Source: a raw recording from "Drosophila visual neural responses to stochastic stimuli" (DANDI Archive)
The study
The authors image neurons of the motion-detection circuit in the optic lobe of living fruit flies by two-photon microscopy, and manipulate single cell types to ask how the timing of excitatory and inhibitory inputs sets the speed tuning of motion detection. T4 (light edges) and T5 (dark edges) are the direction-selective cells; the amacrine cell CT1 is one inhibitory input to T4.

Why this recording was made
It is one of many in the collection, not chosen for what it shows. The female fly expresses GCaMP6f (brighter when calcium rises) in T4 and T5, and tetanus toxin blocks synaptic output of CT1. Left: fluorescence, fixed contrast. Right: dF/F against each pixel's 25th percentile in the clip, black -26.2%, white +165.7%. Excitation 930 nm. The clip covers 0 to 59.69 s, the first 780 of 12762 raw frames, 4 averaged per frame (about 0.31 s each at the stated 13 Hz; a series header says 3 Hz, taken to be an error). Visual stimuli were used in the session, but what was shown during this clip and when is not stored. Scale and orientation are unknown. Frames appear already motion-corrected, which can leave black margins and jumps; bleaching is uncorrected. Stripes or uniform flicker are probably stray stimulus light.

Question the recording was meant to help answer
How do T4 and T5 respond to visual stimuli when CT1 output is blocked?

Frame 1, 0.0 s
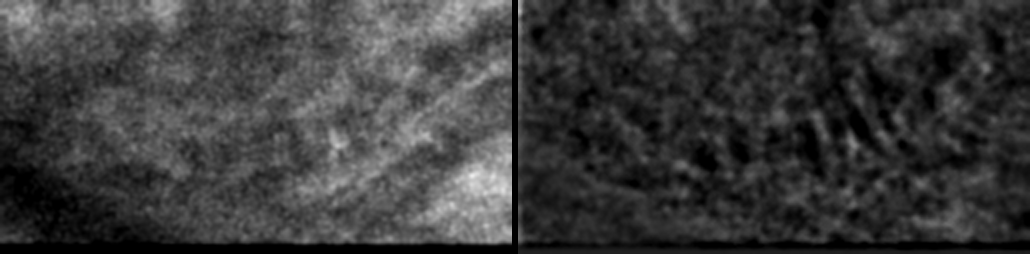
The neuropil here is woven from T4 and T5 processes, the fly's first strongly direction-selective neurons in this pathway. From other work, T4 dendrites lie in the innermost medulla layer and T5 dendrites in the outermost lobula layer. Both send axons to four lobula plate layers, each devoted to one motion direction. A T4 or T5 cell compares excitation and inhibition arriving from neighbouring visual columns, so the order and timing of those inputs make its calcium rise more for one direction. CT1, a wide-field GABAergic amacrine cell whose terminals act as independent column-sized units (PMC7069908), supplies part of that inhibition. It contacts both cell types, T5 with even more synapses than T4 (PMC6338461). Tetanus toxin cleaves neuronal synaptobrevin and so stops its vesicle release, testing how much response size, selectivity and speed tuning depend on it.

At the start, most T4 and T5 processes sit near resting calcium. GCaMP6f fluorescence outlines oblique bands, probably layers or neurite bundles, though the anatomy cannot be assigned securely and T4 cannot be told from T5. The dF/F is low and mottled throughout, without a coherent active patch. Fine paired light and dark streaks may reflect slight tissue displacement as much as calcium. Losing CT1 output therefore has not left the population uniformly highly active relative to its own baseline, although absolute resting calcium cannot be judged.

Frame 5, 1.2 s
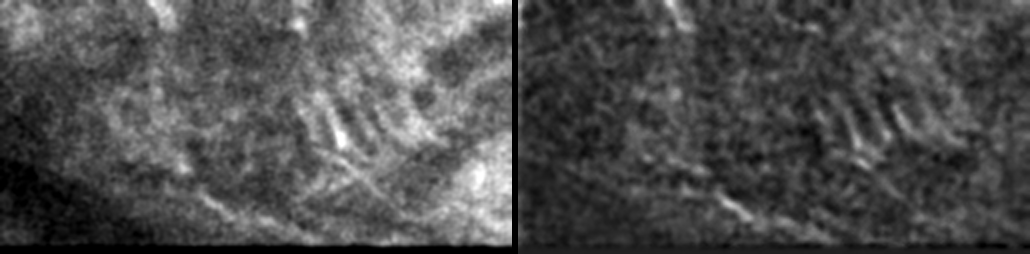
The T4 and T5 population probably undergoes a brief, field-wide calcium rise in this first second, while the optic lobe also moves through the focal plane. Tissue fluorescence climbs to about a quarter above its usual level by 1.2 s, and the rise is spread over the field rather than confined to the sharpened fibres. Other flies in this collection, including two without manipulation, also brighten within the first second or so, as if the start of scanning or of the display excites the pathway.

Movement clearly adds to it. Four or more short, roughly parallel processes sharpen gradually from 0.6 s, along with a thin fibre crossing below them and a separate slender bundle at the neuropil's lower edge. Over the same time the long oblique band, briefly brighter at 0.3 s when the tissue also shifts sideways, fades and breaks up. Such an exchange of whole structures fits axial movement, perhaps from the fly's muscles or gut.

The regular spacing of the parallel processes suggests neurites following the retinotopic columns, though their identity is unproven. Without the stimulus timing, the rise cannot be credited to motion input or to CT1's silencing.

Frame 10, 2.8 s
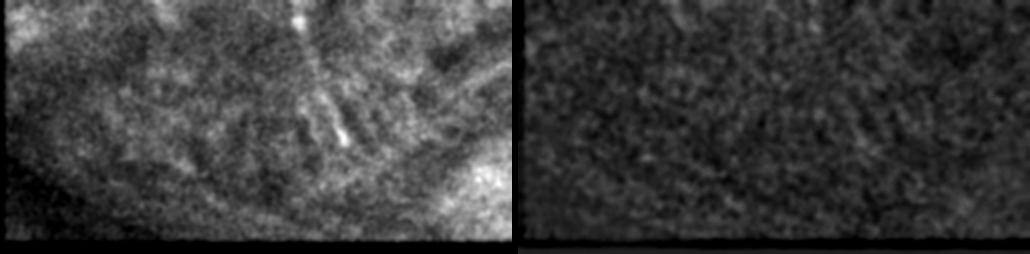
The T4 and T5 population comes to rest near its usual calcium level, as the tissue probably settles back toward a position it often occupies in the clip. By 2.8 s dF/F is almost flat, yet one of the parallel processes is still bright in raw fluorescence and now appears continuous with a bright spot farther up, as though one long neurite. Its brightness therefore probably reflects how much GCaMP6f it holds in this plane, not raised calcium.

The structures leave on different schedules. The thin crossing fibre is largely lost within 0.3 s, just as the bundle at the neuropil's lower edge strengthens; that bundle then fades by about 2.5 s, while oblique bands re-emerge beside the columns. Margins from motion correction also widen, which favours displacement, though GCaMP6f decay could add to the slower fading. Without CT1 output, these neurites show no sustained calcium rise above baseline here.

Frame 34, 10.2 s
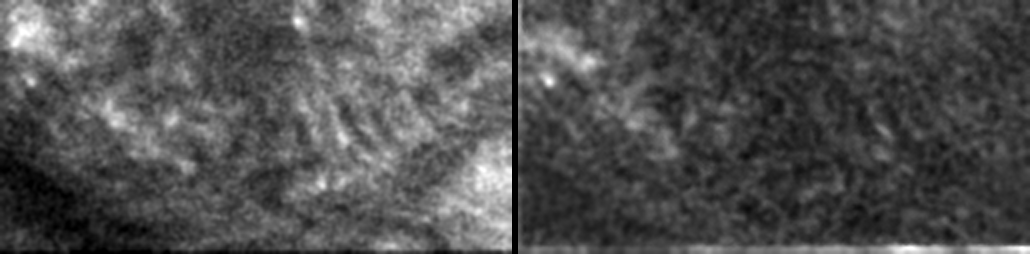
A group of T4 or T5 neurites on the far side of the neuropil from the parallel processes probably raises its calcium, the most convincing candidate for a neural response so far. A compact patch at the upper far-side border brightens at 7.7 s, peaks at 8.0 s and has faded by 8.6 s. An oblique band then emerges at 9.5 s, and at 9.8 to 10.2 s it is raised in both raw fluorescence and dF/F, with two brighter spots at 10.2 s. The parallel columns keep much the same layout and change little, and the band lacks the paired light and dark streaks that crossed them at 4.0 s, so calcium explains it better than displacement.

The patch's fading within about a second suits GCaMP6f. Meanwhile the whole tissue, dimmest from about 6 to 7.5 s, has brightened since 8 s by some 10 to 25%. In other flies of this collection, including two without manipulation, the T4 and T5 population also rises from 8 to 9 s into the recording. A visual stimulus common to these sessions therefore probably began then, with stray stimulus light adding a little to the glow. If so, these neurites can still be driven visually without CT1 output; selectivity and speed tuning remain untested here.

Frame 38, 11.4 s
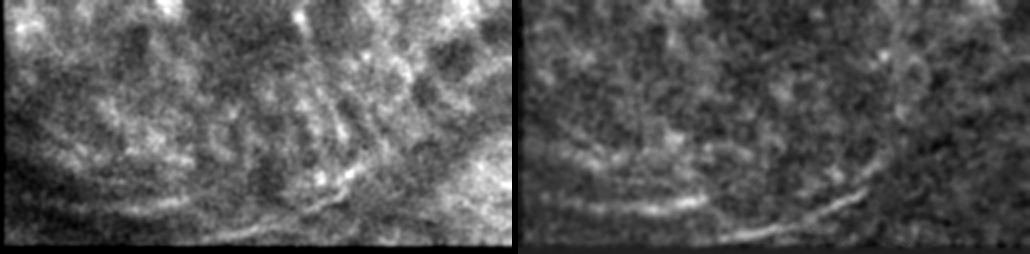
The optic lobe probably shifts through the focal plane again, bringing long, smooth T4 or T5 fibres along the neuropil's lower edge into view. First a diffuse strip appears just below the parallel columns at 11.1 s, then by 11.4 s two slender curved fibres stand out sharply, in much the same region as the bundle seen in the first seconds. A new margin from motion correction opens at the same time. Their high dF/F therefore probably means they are usually out of plane, though calcium in axons cannot be excluded. Their course along the border suggests neurites running in a tract, a guess from shape alone.

The far-side band fades before this, losing its brightest spot within 0.3 s but most of its dF/F only by 10.8 s, while the surrounding tissue holds its place. That gradual fall suits GCaMP6f decay, so the band remains a good calcium candidate. The tissue as a whole is still brightening, to about a third above its quiet level by 11.4 s, and the rise extends well beyond the new fibres. A growing population response to the stimulus that probably began near 8 s would explain this, though stray light and out-of-focus fibres must contribute.

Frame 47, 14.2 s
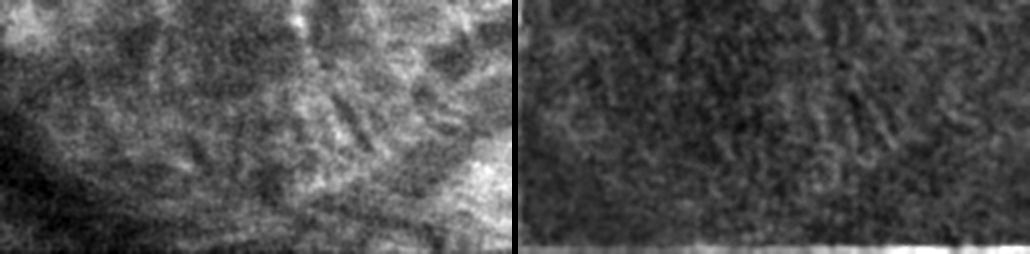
The T4 and T5 population is at its widest activity so far, with tissue fluorescence about a third above its quiet level from 11.7 to 13.2 s, then falling to roughly a fifth above it by 14.2 s. Unmanipulated flies in this collection also peak near 13 s, so a shared visual stimulus is the likeliest driver; some of the glow may be stray stimulus light.

Within it, a small cluster of neurites beside the parallel columns undergoes a probable local calcium rise, now the strongest response candidate. The cluster is faint at 11.7 s, clearly raised by 12.0 s, brightest at 12.9 s, and a weak remnant by 13.5 s. It stays in one place and brightens in raw fluorescence too. A smaller spot nearer the columns is up at 12.0 to 12.3 s but gone by 12.9 s, so the two do not share one time course. This speed suits GCaMP6f, and the compact shape suits dendrites or terminals of a few neighbouring cells.

Tissue motion still competes: the lower-edge fibres slip out of view unevenly, and paired streaks cross the columns at 13.2 to 13.5 s, as the cluster fades. If real, the rise shows local, self-terminating excitation without CT1 output, but not its tuning.

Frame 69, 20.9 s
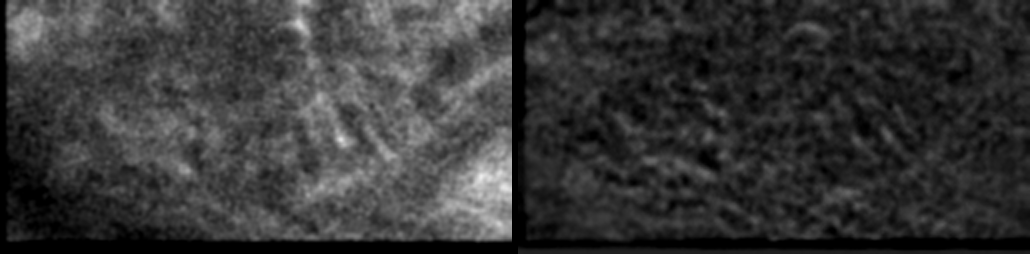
Different small sets of T4 or T5 neurites brighten one after another, while the population as a whole stays moderately raised until 17.5 s and only then settles. A process crossing the feet of the parallel columns, faintly visible at 14.5 s, brightens at 15.4 s with a separate spot beside it, and is gone by 16.3 s. Its course resembles the thin crossing fibre of 1.2 s, so it may be a fibre passing through focus rather than an active cell. At 16.9 s diffuse patches rise among the columns and on the far side, and a curved process beyond the columns follows at 17.2 to 17.8 s, with tissue fluorescence about a quarter above its quiet level. A slender fibre along the neuropil's lower border, visible from 17.2 s, sharpens as the whole tissue shifts at 18.2 to 18.5 s, so it is probably displacement.

The strongest local signal comes at 19.7 s, when a hooked process below the columns and several spots among them rise in raw fluorescence and dF/F; by 20.9 s they have faded. The columns largely keep their layout, which favours calcium, but lower-edge fibres appear alongside and margins shift. Paired streaks at 20.9 s mark another displacement. If real, excitation without CT1 output remains local and short.

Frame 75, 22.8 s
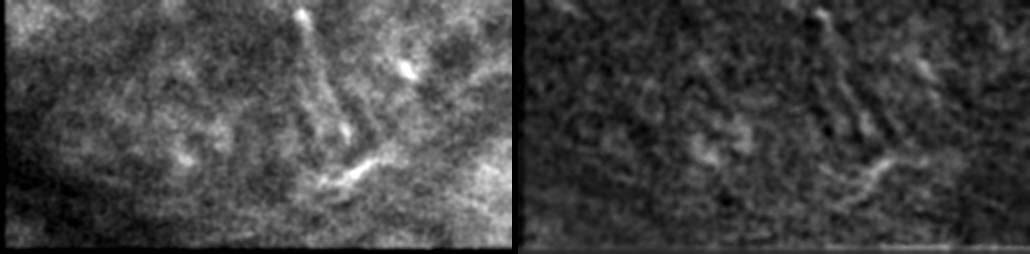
A T4 or T5 neurite at the feet of the parallel columns probably undergoes an abrupt calcium rise, near the hooked process that brightened at 19.7 s. The population sits near baseline at 22.2 s. By 22.5 s a forked process there is bright in raw fluorescence and dF/F, while the columns above barely change. That isolation and an onset within about 0.3 s fit GCaMP6f reporting local excitation. Its shape overlaps only partly with the 19.7 s process, and it runs across the line of the crossing fibre seen at 15.4 s, so these are probably not all the same cell.

By 22.8 s further spots brighten on both sides of the columns, including a loose cluster toward the dim far side. This wider recruitment is less secure: paired streaks now flank the columns, the forked process has changed shape, and the lower margin has shifted, so displacement probably contributes. Excitation without CT1 output still looks sparse, and its tuning remains unknown.

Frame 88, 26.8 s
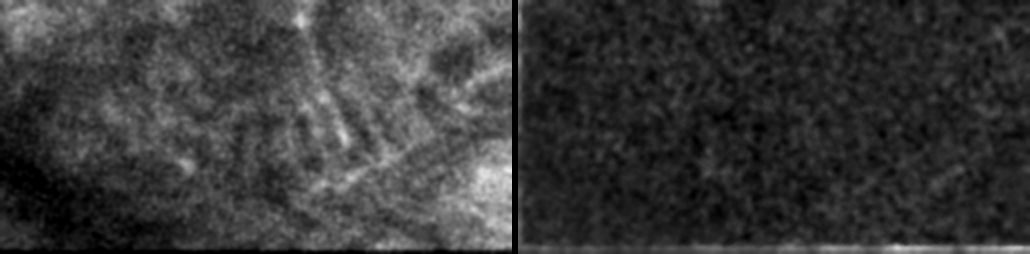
Local groups of T4 or T5 neurites probably raise their calcium at staggered times across the neuropil. The loose cluster toward the dim far side peaks at 23.1 s, a patch against the parallel columns at 23.4 s, and a rounded patch beyond the columns at 24.0 s, all near baseline by 24.6 s. Because these neurons are arranged retinotopically, a moving stimulus could produce such an order. However, the site beyond the columns was already raised at 22.8 and 23.1 s, together with the cluster, before dipping and rising again, so a single sweep across the field does not fit well. The process at the columns' feet stays bright until 24.0 s, so it may be driven differently.

The columns keep their layout and the paired streaks largely disappear while the patches peak, except at 23.7 s when the tissue shifts, so I now consider the wider recruitment at 22.8 s more credible as calcium. Small curved processes at the edge farthest beyond the columns brighten at 24.9 to 25.5 s. The long border fibre seen briefly at 26.2 s is more likely displacement. Other flies of the collection also fall quiet at about 25 to 27 s, as if a stimulus ended. Without CT1 output, the local rises still end within about two seconds.

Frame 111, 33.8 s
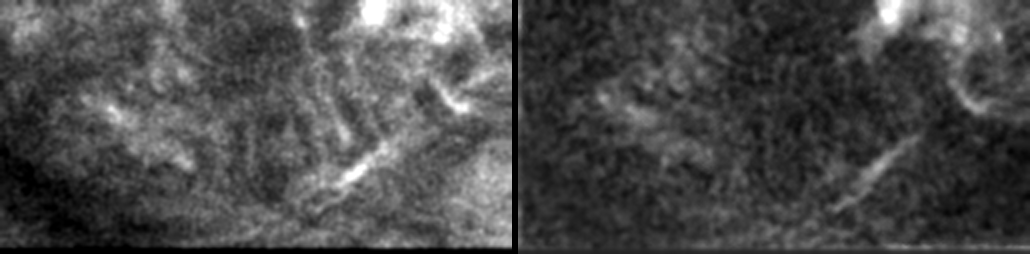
T4 and T5 neurites at several separate sites probably raise their calcium together, with the strongest peak so far, after some six seconds of mostly quiet tissue. The pause is not silent. A spot beyond the columns flashes at 27.4 s, a patch against the columns rises at 30.8 s near where one did at 23.4 s, together with a diffuse area toward the far side, and a pair of spots at the upper far-side border climbs from 32.3 s, peaks at 32.9 s and fades by 33.5 s. The tissue is steady during this last rise and its time course suits GCaMP6f, which makes it one of the cleanest calcium signals yet.

By 33.8 s a patch beyond the parallel columns approaches or reaches the top of the dF/F scale, a curved process there is raised, and a straight process at the columns' feet and a broad far-side band rise more modestly. The columns between them barely change. Other flies, including unmanipulated ones, also leave a quiet period near 33 s, so a common visual stimulus is the likeliest drive. Displacement may contribute where the bright tissue below the columns dims. If largely calcium, T4 and T5 can still be quiet and then strongly excited without CT1 output, but the missing inhibition cannot be judged from this fly alone.

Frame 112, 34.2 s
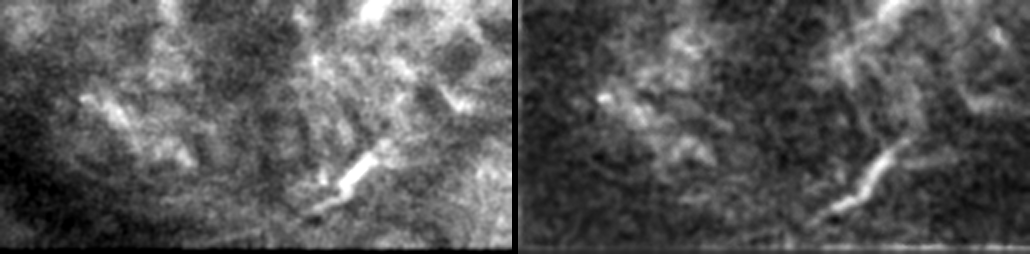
The T4 and T5 population reaches the peak of this episode, with tissue fluorescence nearly a third above its quiet level and calcium probably rising at more sites than it falls. Within 0.3 s the process at the columns' feet brightens strongly in raw fluorescence and dF/F, and the far-side band also strengthens, with more spots beside it. The patch beyond the columns loses its brightest core but spreads toward them. A faint lacework now fills the previously quiet columnar region, including strands running toward the foot process, perhaps branches of the same cells. The columns' exclusion at 33.8 s was therefore brief, and may have reflected timing more than selectivity.

These staggered changes suit local inputs arriving at different times, as a stimulus sweeping across columns might produce, but displacement competes: the foot process goes from straight to kinked, and the distinct column with its bright upper spot is lost. The foot process lies in much the same place as the forked one of 22.5 s and has a similar shape, so the same cell may be excited again. Without CT1 output, activity across sites is not locked together; direction preference remains untested.

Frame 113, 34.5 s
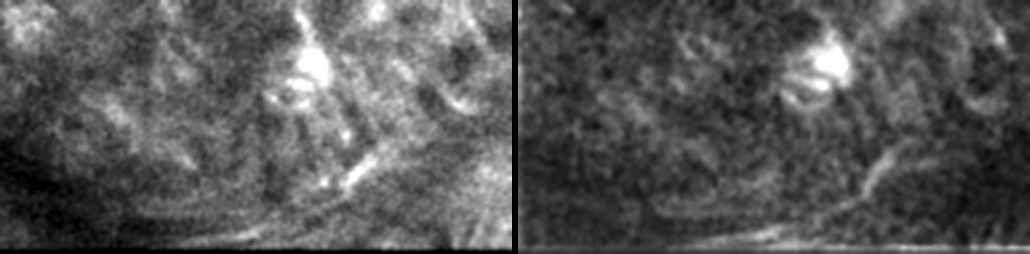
A compact T4 or T5 arbor at the opposite end of the parallel columns from the foot process probably undergoes a large, abrupt calcium rise, the strongest local signal so far. Within 0.3 s it goes from part of the faint lacework to a patch at the top of the dF/F scale, also bright in raw fluorescence. A stalk and two curved side branches light up with it, suggesting the terminal or dendrite of one or a few neighbouring cells filling with calcium together.

Meanwhile the foot process and far-side band lose much of their signal. This supports timing, rather than exclusion, as the reason the columns were quiet at 33.8 s, and suits local inputs arriving in turn, perhaps from a stimulus.

Lower-edge fibres reappear and column outlines sharpen, so the plane has probably shifted too, which may explain some of the dimming and exaggerate the rise. Strong local excitation still occurs without CT1 output; whether it is larger than normal needs a control.

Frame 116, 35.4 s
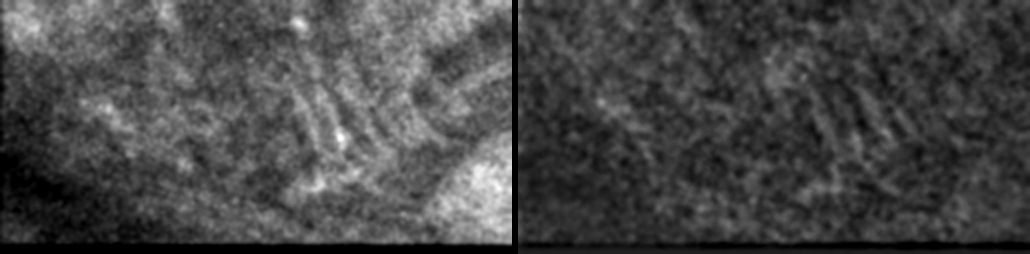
The compact T4 or T5 arbor loses its signal step by step, at a pace that calcium clearance and GCaMP6f decay could produce. Its peak dF/F falls by about 40 to 55% in each 0.3 s interval, from the top of the scale at 34.5 s to about 100% at 34.8 s, about 50% at 35.1 s and about 25% at 35.4 s. The tissue outside it keeps its pattern about as well between 34.5 and 35.1 s as in quiet moments. This supports the 34.5 s rise as largely calcium in one or a few cells.

Movement still alters the picture: the bright core gives way to a stalk and loops by 34.8 s, the lower-edge fibres fade over the same second, and a larger change of plane comes by 35.4 s, when the columns return sharply with their bright upper spot and the bright tissue below. The long neurite with a hooked end at 35.1 s is better read as a column passing through focus. Other sites fade together with the arbor, so the population as a whole is switching off. Without CT1 output, it still returns near baseline, with no prolonged activity after this episode so far.

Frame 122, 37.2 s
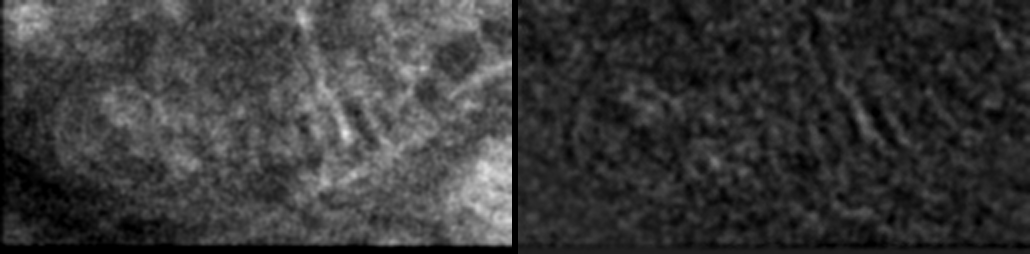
A T4 or T5 neurite on the far side of the neuropil, near where the band appeared at 10.2 s, may undergo a brief calcium rise, but displacement is at least as likely. It is weakly raised at 35.4 s, stands out as a short, slightly bent process in raw fluorescence and dF/F at 35.7 s, and is almost gone by 36.0 s. A small GCaMP6f signal could fall much of the way in that time, but near-complete loss of a whole process is abrupt. The lower motion-correction margin also changes, and the columns lose definition alongside it.

The population then rests near baseline until 36.9 s, although the bright column and its upper spot remain visible, again showing that raw brightness need not mean raised calcium. At 37.2 s faint mottling returns on the far side, but paired streaks along the columns indicate renewed movement, so I would not call it a response. Without CT1 output, T4 and T5 show no sustained activity after the 33.8 s episode; tuning stays untested.

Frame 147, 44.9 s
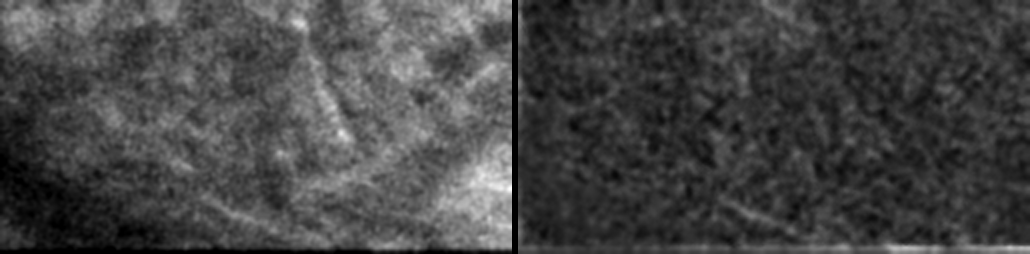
T4 and T5 neurites at several separate sites probably raise their calcium again at 42.5 s, after some five seconds in which the population stays mostly near baseline. The exception is a small rise among the parallel columns at 41.2 to 41.5 s, gone by 42.2 s. Then a chain of spots along the far-side margin and a branched process between there and the columns' upper ends brighten in raw fluorescence and dF/F, while the columns keep their layout. That selectivity favours local excitation, visually driven or spontaneous, though a widened margin shows the tissue also moved. The branched process's site is still raised, as a diffuse patch, at 42.8 s.

By 43.7 s those sites have faded and a tapered far-side process is bright instead, but the whole tissue is displaced then and at 44.0 s, with paired streaks across much of the neuropil, so this is probably motion. At 44.3 s, with the tissue back in place, two small spots brighten against the columns, close to the patches of 23.4 and 30.8 s. They fade by 44.6 s, a credible local calcium rise and perhaps repeated excitation of the same cells. At 44.9 s dF/F is nearly flat, and a straight lower-edge fibre probably marks another plane shift. Without CT1 output, activity can recur at several sites and still end within a few seconds.

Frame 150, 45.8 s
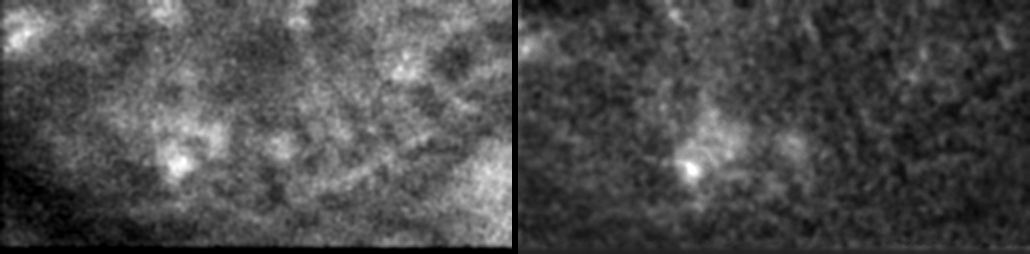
T4 or T5 neurites between the parallel columns and the dim far side probably undergo a local calcium rise, among the better response candidates so far. The population is still near baseline at 45.2 s, with only a faint haze there. By 45.5 s a cluster of spots and a rounded patch nearer the columns are both bright in raw fluorescence and dF/F. By 45.8 s the cluster has merged into a diffuse patch with one intense spot, while the column-side patch dims and a short process between them is lost.

The column-side patch lies where two spots brightened at 44.3 s, which favours repeated calcium entry in the same neurites over new ones arriving. The staggered peaks suggest separate local inputs, perhaps from a stimulus, though spontaneous firing is possible. The diffuse glow may be fine or slightly out-of-focus branches. Displacement still contributes: paired streaks cross the columns until 45.5 s, the columns then blur, and the lower-edge fibre disappears. Local excitation recurs without CT1 output; its tuning remains untested.

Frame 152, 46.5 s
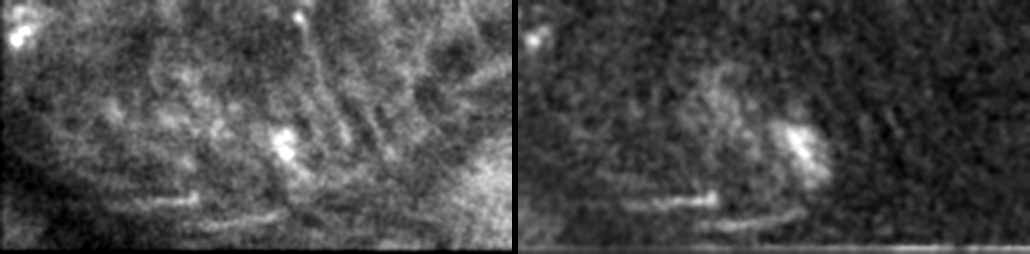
A T4 or T5 process beside the parallel columns probably undergoes a real local calcium rise, and this one is unusually well separated from movement. The optic lobe first shifts through focus: by 46.2 s the columns sharpen, two lower-edge fibres appear, and the intense spot seen at 45.8 s vanishes. From 46.2 to 46.5 s, however, the columns and fibres largely hold their positions and shapes, while the slender oblique process between them swells into a bright patch in raw fluorescence and dF/F. The patch's glow probably includes fine branches of one or a few cells.

A paired spot at the upper far-side border is bright too, but it was already bright at 45.8 s and near its usual level at 46.2 s. Calcium could hardly clear and return so completely in that time, so this spot is probably moving in and out of the plane. The fibres' high dF/F again looks mainly like a plane change, though their slight further brightening could include calcium. I trusted the staggered peaks at 45.8 s too much, since defocus could explain the column-side dimming. Strong local excitation persists without CT1 output; its trigger remains unknown.

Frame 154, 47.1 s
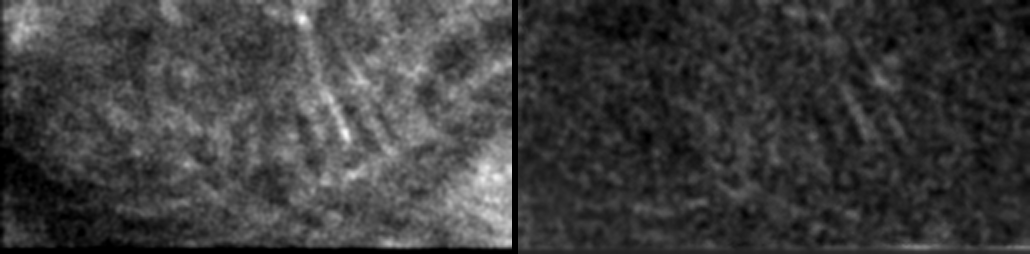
The active process beside the columns goes dark as the lower-edge fibres slip out of view, so loss of calcium and a change of plane are hard to separate. The patch loses about two thirds of its dF/F by 46.8 s and is near baseline by 47.1 s, while both fibres lose nearly all their signal in one step. The main column stays in view throughout, a little softer at 46.8 s and sharp by 47.1 s. This fall is faster than the compact arbor's after 34.5 s, and fibres vanishing with it point to movement, although the rest of the tissue keeps much the same pattern. A faint haze where the patch was may be residual calcium. The rise at 46.5 s remains credible, but I overstated its separation from movement, since the whole episode fell within one brief plane excursion.

The far-side spot behaves differently: it keeps its place and shape, dims only slightly at 46.8 s and is gone by 47.1 s. So sharp an end, after its flicker since 45.8 s, does not look like a smooth GCaMP6f decay, so depth probably matters here too. Without CT1 output, the visible T4 and T5 population is again near baseline.

